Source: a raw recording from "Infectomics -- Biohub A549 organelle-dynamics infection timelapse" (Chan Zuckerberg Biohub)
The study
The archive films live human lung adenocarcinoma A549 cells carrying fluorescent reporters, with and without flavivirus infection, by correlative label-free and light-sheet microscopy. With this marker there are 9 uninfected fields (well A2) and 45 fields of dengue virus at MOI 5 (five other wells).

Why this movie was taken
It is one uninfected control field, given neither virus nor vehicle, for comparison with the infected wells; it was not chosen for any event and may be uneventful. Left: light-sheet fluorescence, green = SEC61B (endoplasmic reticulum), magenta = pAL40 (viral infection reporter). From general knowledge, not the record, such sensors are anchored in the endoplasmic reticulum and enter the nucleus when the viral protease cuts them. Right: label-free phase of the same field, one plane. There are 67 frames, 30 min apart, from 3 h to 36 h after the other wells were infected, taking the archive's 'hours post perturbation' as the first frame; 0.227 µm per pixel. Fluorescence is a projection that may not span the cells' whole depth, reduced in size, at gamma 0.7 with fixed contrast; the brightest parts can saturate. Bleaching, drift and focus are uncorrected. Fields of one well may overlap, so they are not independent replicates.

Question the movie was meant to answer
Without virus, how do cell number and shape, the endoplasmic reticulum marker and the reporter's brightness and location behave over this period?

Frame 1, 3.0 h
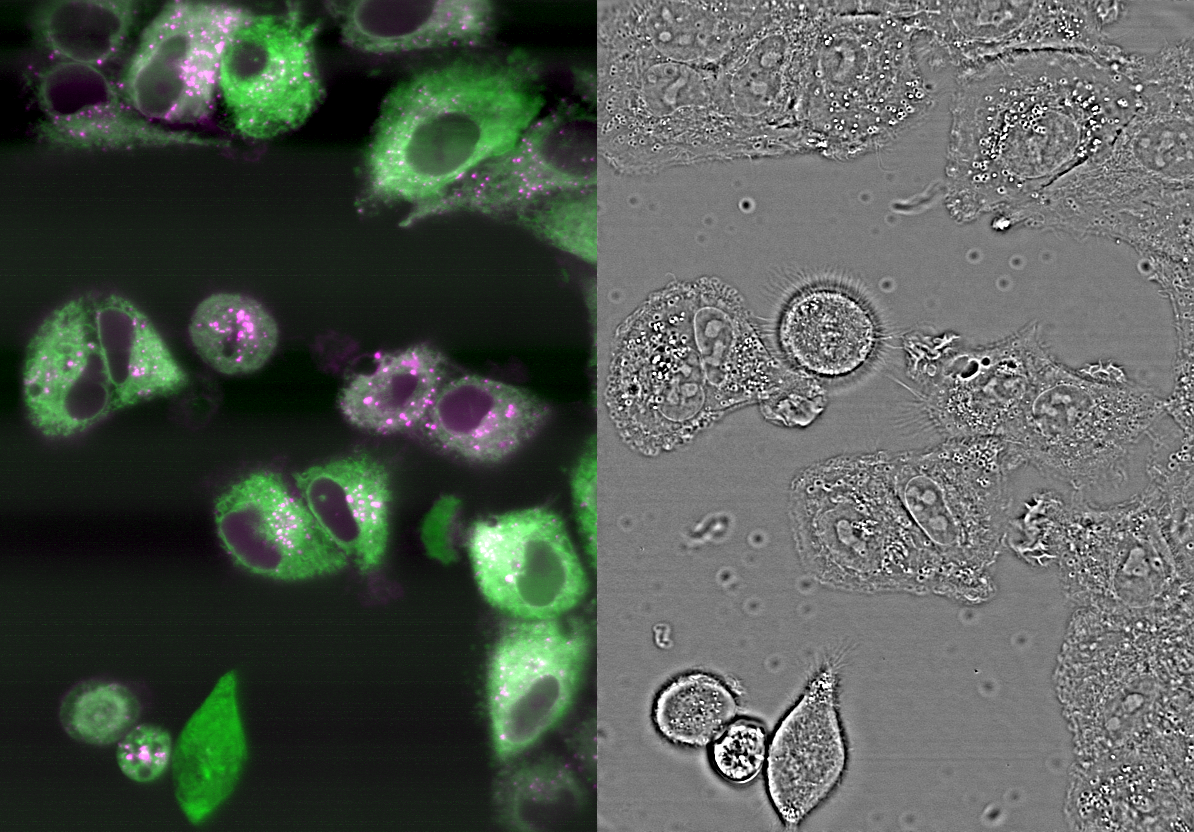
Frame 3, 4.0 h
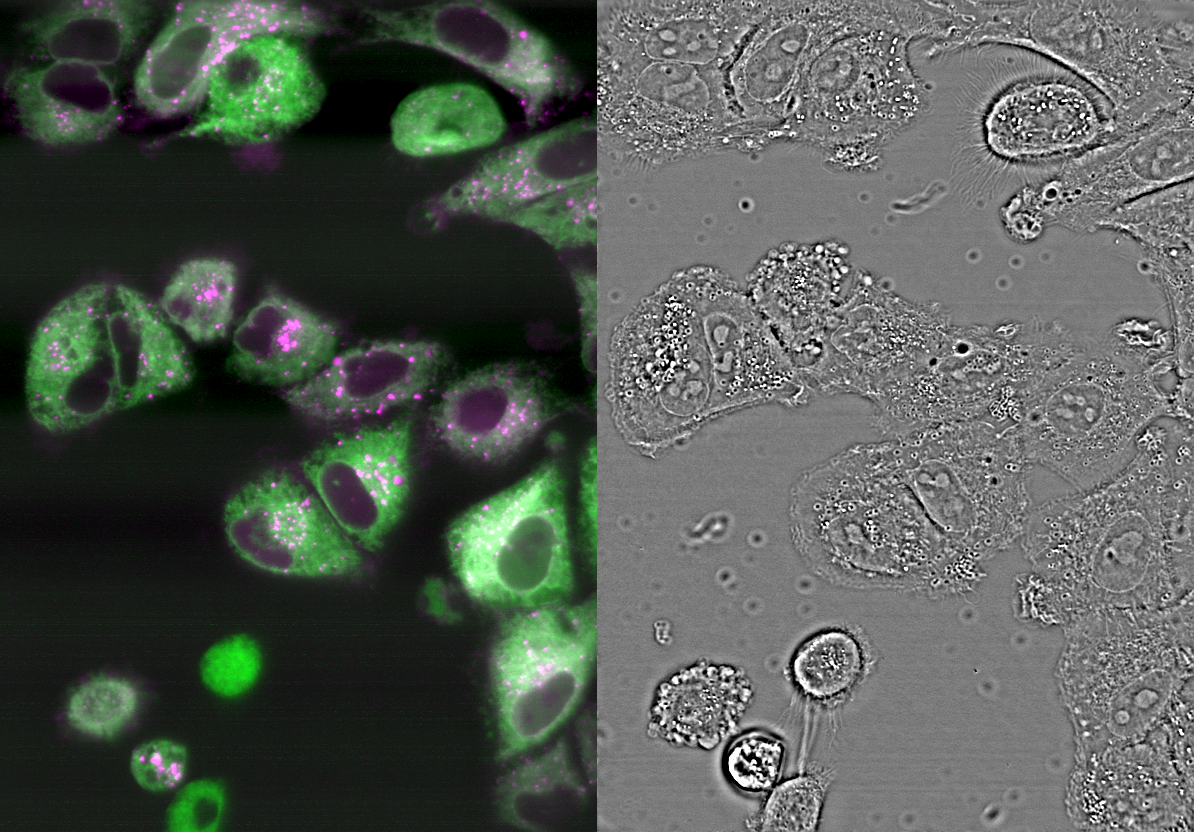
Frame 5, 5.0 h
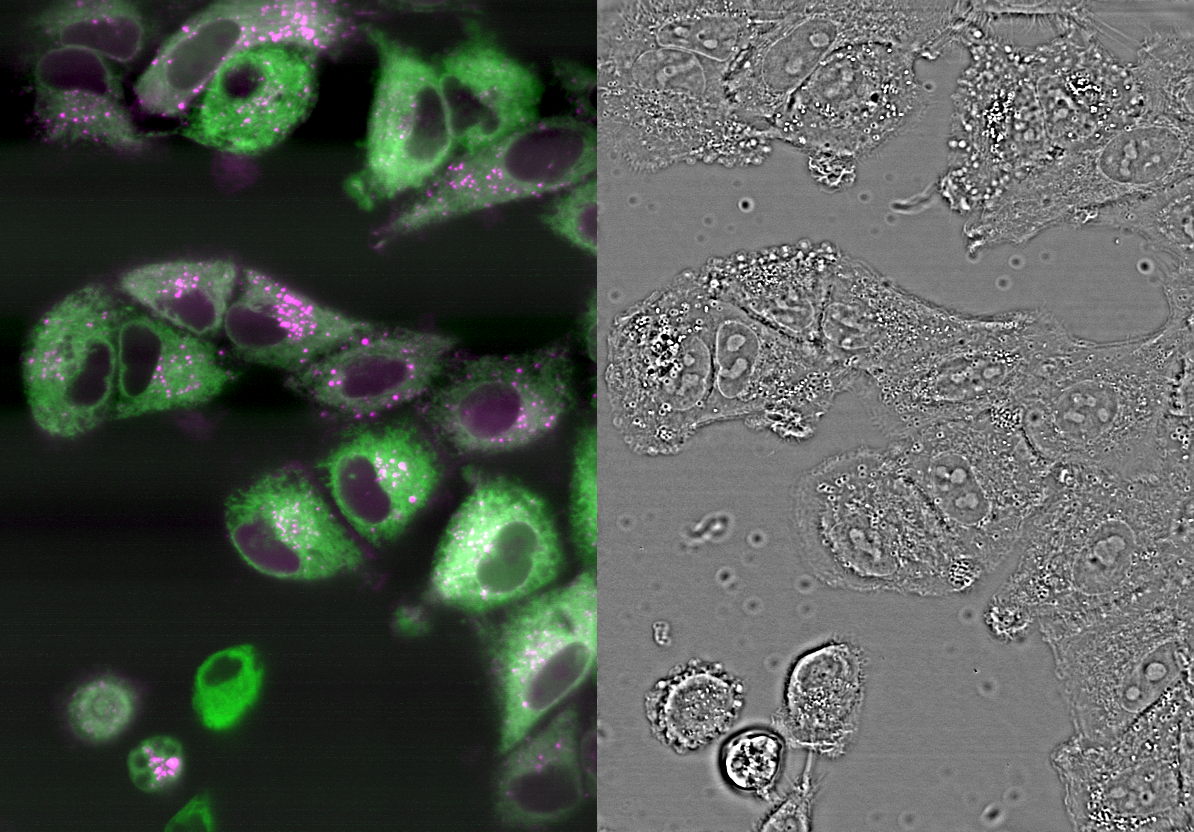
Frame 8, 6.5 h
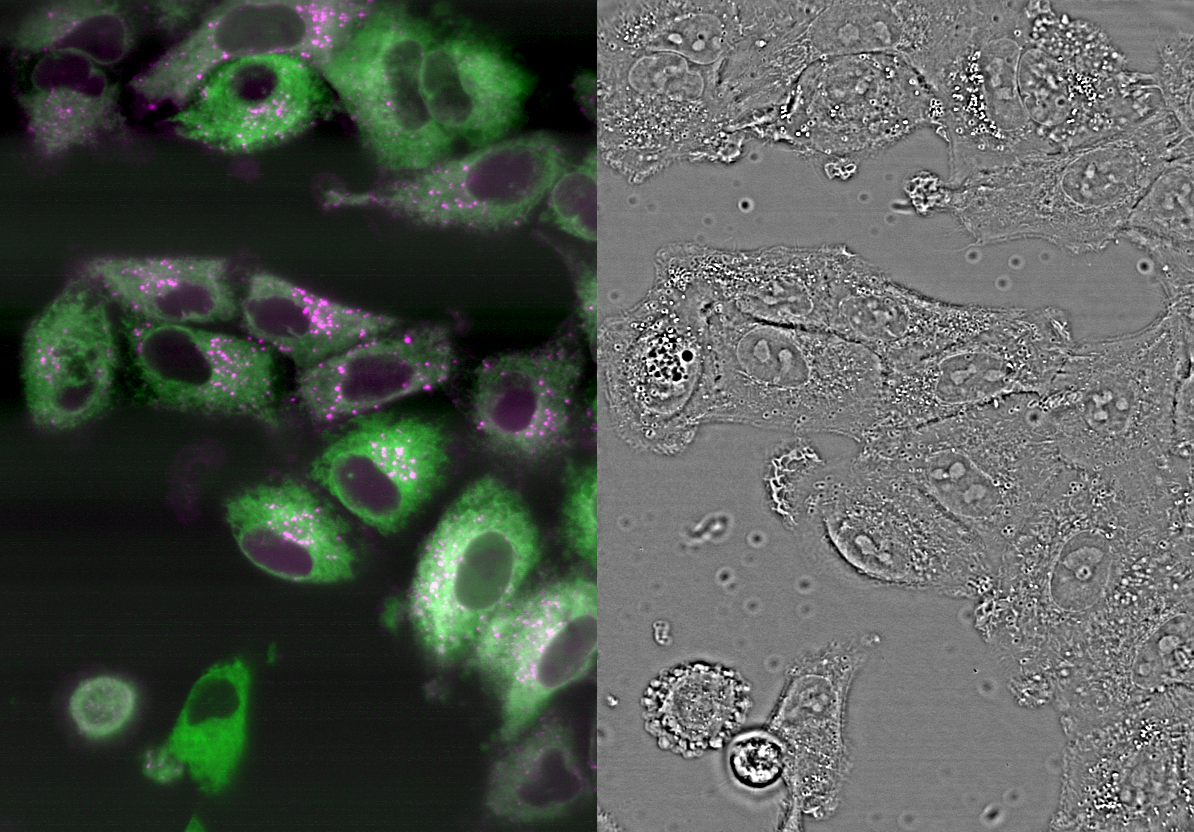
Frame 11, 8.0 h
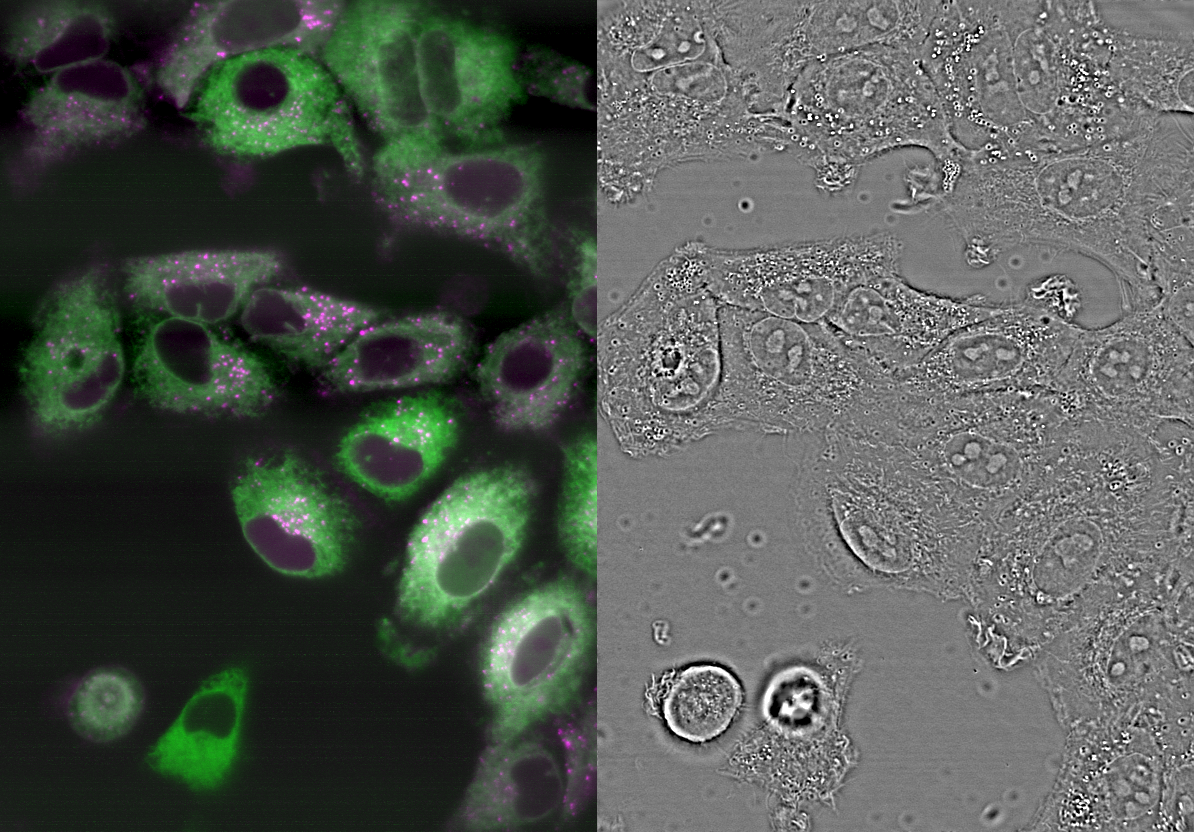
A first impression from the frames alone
Bright reporter puncta disappear without virus while the average reporter signal barely falls. Frames: bright pAL40 puncta fall from over 200 at 3 h to about 40 at 18 h and a handful at 36 h, while the mean reporter signal falls only about 13%. Late puncta-rich entrants also lose theirs. Inference: the protein may move from a concentrated compartment to the diffuse ER pool, or the puncta may be a slowly renewed, bleached pool left from plating or drug selection. Uniform dimming does not easily explain losing puncta but not the mean, although a large constant background in the mean could. An infected well read only by puncta or texture would inherit this drift.

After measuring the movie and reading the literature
Imaging itself probably bleaches the reporter's bright dots
Bright dots of an infection reporter faded several-fold in all four uninfected fields measured, yet some cells that wandered in from outside the filmed area a day later still carried bright dots, most of which then faded, so repeated illumination is the likeliest cause, although no unfilmed well was available to prove it.

The decisive test, an unimaged sister well, is not available, so the cause below is inferred.

In uninfected A549 cells the viral-protease reporter starts in two places: a diffuse ER-like pool and many bright cytoplasmic puncta. The puncta fade. In four of four control fields, all from one well, their excess in central cells falls to 11-16% by 36 h; in the main movie the half-life is about 6 h. Contrast in the ER channel rises, so focus is not the reason, and early saturation hides some loss.

The second half of the observation fails. The average reporter signal looks steady because cell cover grows from 35% to 69% of the field; per cell pixel, with background removed, it falls 59%. Diffuse reporter and SEC61B fall alike, to 47% and 44%. There is no conserved pool into which the puncta could be moving. Puncta do fall several-fold further than the diffuse signal, and that difference is real.

Cells crossing the border supply a partial control. After 18 h, 21 of 24 newly appearing strong clusters of puncta begin within 61 px of an edge; the three exceptions were a cell fragment, counted twice, and a rounding mitotic cell. In one field four entrants matched the residents' starting brightness about a day into the experiment. Of 16 edge clusters followed automatically, 14 faded and two did not. The one entrant followed by hand for 9 h fell from 24.5 to 2.8 beside flat residents, with a half-life of 3.3 h, apparently by dimming in place.

Several results go against a simple reading. A second entrant did not fade over 3 h. The tracked entrant faded faster than residents had, where equal dose predicts equal rate. Average border signal is enriched at only some edges, and puncta density at none, so many entrants are not puncta-rich.

On balance I infer that imaging bleaches a barely renewed pool while the ER pool is partly refilled. Puncta are much weaker in green, consistent with lysosomes retaining an acid-tolerant red protein, a known behaviour, but no lysosome marker was imaged. A clock-driven loss with a persistent minority of cells remains possible, and light-driven clearance is not separable.

Two of two infected fields lose extranuclear puncta at a similar early rate, so a puncta or texture score should be corrected against controls. The record describes none of this and no paper was found. It is a useful warning with a probably ordinary cause.

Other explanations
(a) Clock-driven biology (recovery from plating, medium change, selection, density), with a minority of cells keeping puncta: about 0.2. For: every field loses puncta while density doubles; most entrants are not puncta-rich. Against: some outside cells, on the same clock, still carry start-level puncta at 20-27 h, and 14 of 16 followed edge clusters then faded. The fraction of outside cells that keep puncta was not measured.
(b) Transfer from puncta to the diffuse ER pool: about 0.03. For: the puncta-to-diffuse ratio falls. Against: the diffuse pool also falls, to 41-53% in 4 of 4 fields, and falls with the puncta in the one tracked entrant.
(c) Dilution by division or spreading as main cause: about 0.05. It could explain part of the roughly twofold fall in green and diffuse red. Against: half-lives of 6-10 h for puncta are short for dilution, and the one tracked entrant showed no division in 9 h.
(d) Defocus, limited projection depth, saturation or display as cause of the puncta loss: less than 0.03; green fine contrast rises and saturation biases the other way. Averaging and display do explain the 'barely falling' mean.
(e) Light-induced clearance or exocytosis: about 0.1 (counted within exposure-dependent loss); untested.

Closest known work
Nearest opened: PMC3931630 (passages read): mRFP/mCherry fluorescence persists in lysosomes and the tag can be cleaved from its partner there. Same: a likely reason for long-lived red puncta. Differs: lysosomal proteins, no loss during time-lapse.
PMC10136497 (passages read): ss-mRFP-GFP-KDEL and SRAI-KDEL give red- or TOLLES-only lysosomal puncta from ER-phagy, few at basal state. Differs: no viral sensor, no exposure effect.
PMC9640912 (passages read): FlavER, an ER-anchored dengue protease reporter with nuclear release; mentions non-specific proteolysis of mCherry. Differs: the passages returned report no puncta decay in uninfected cells.
PMC7871415 (search abstract only, not opened): photobleaching in time-lapse is widely known and correctable. Differs: whole-image intensity.
Left as new: only the unequal fading of two pools of this particular reporter, and use of border entrants as a partial unimaged control. No new mechanism.

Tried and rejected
The first measurement script returned nothing, probably a time-out, and was replaced by a faster one. Absolute and relative puncta counts pick up ER texture and gave no edge enrichment. Mean border-versus-centre signal was mixed: higher at some edges late on (main top 6.4 vs 2.5; A_2_001001 bottom 5.6 vs 2.6), lower at others (main bottom 1.0 vs 2.5; A_2_000000 top 0.5 vs 2.4). Automated half-lives scattered 0.6-7.7 h with two non-fading cases, and the tracker may jump or lose cells. A second hand-measured entrant showed no fading in its 3 h window. A test for overlap between fields gave no credible match (phase correlation 0.13 at most). A search for the same migration-in argument found nothing relevant.

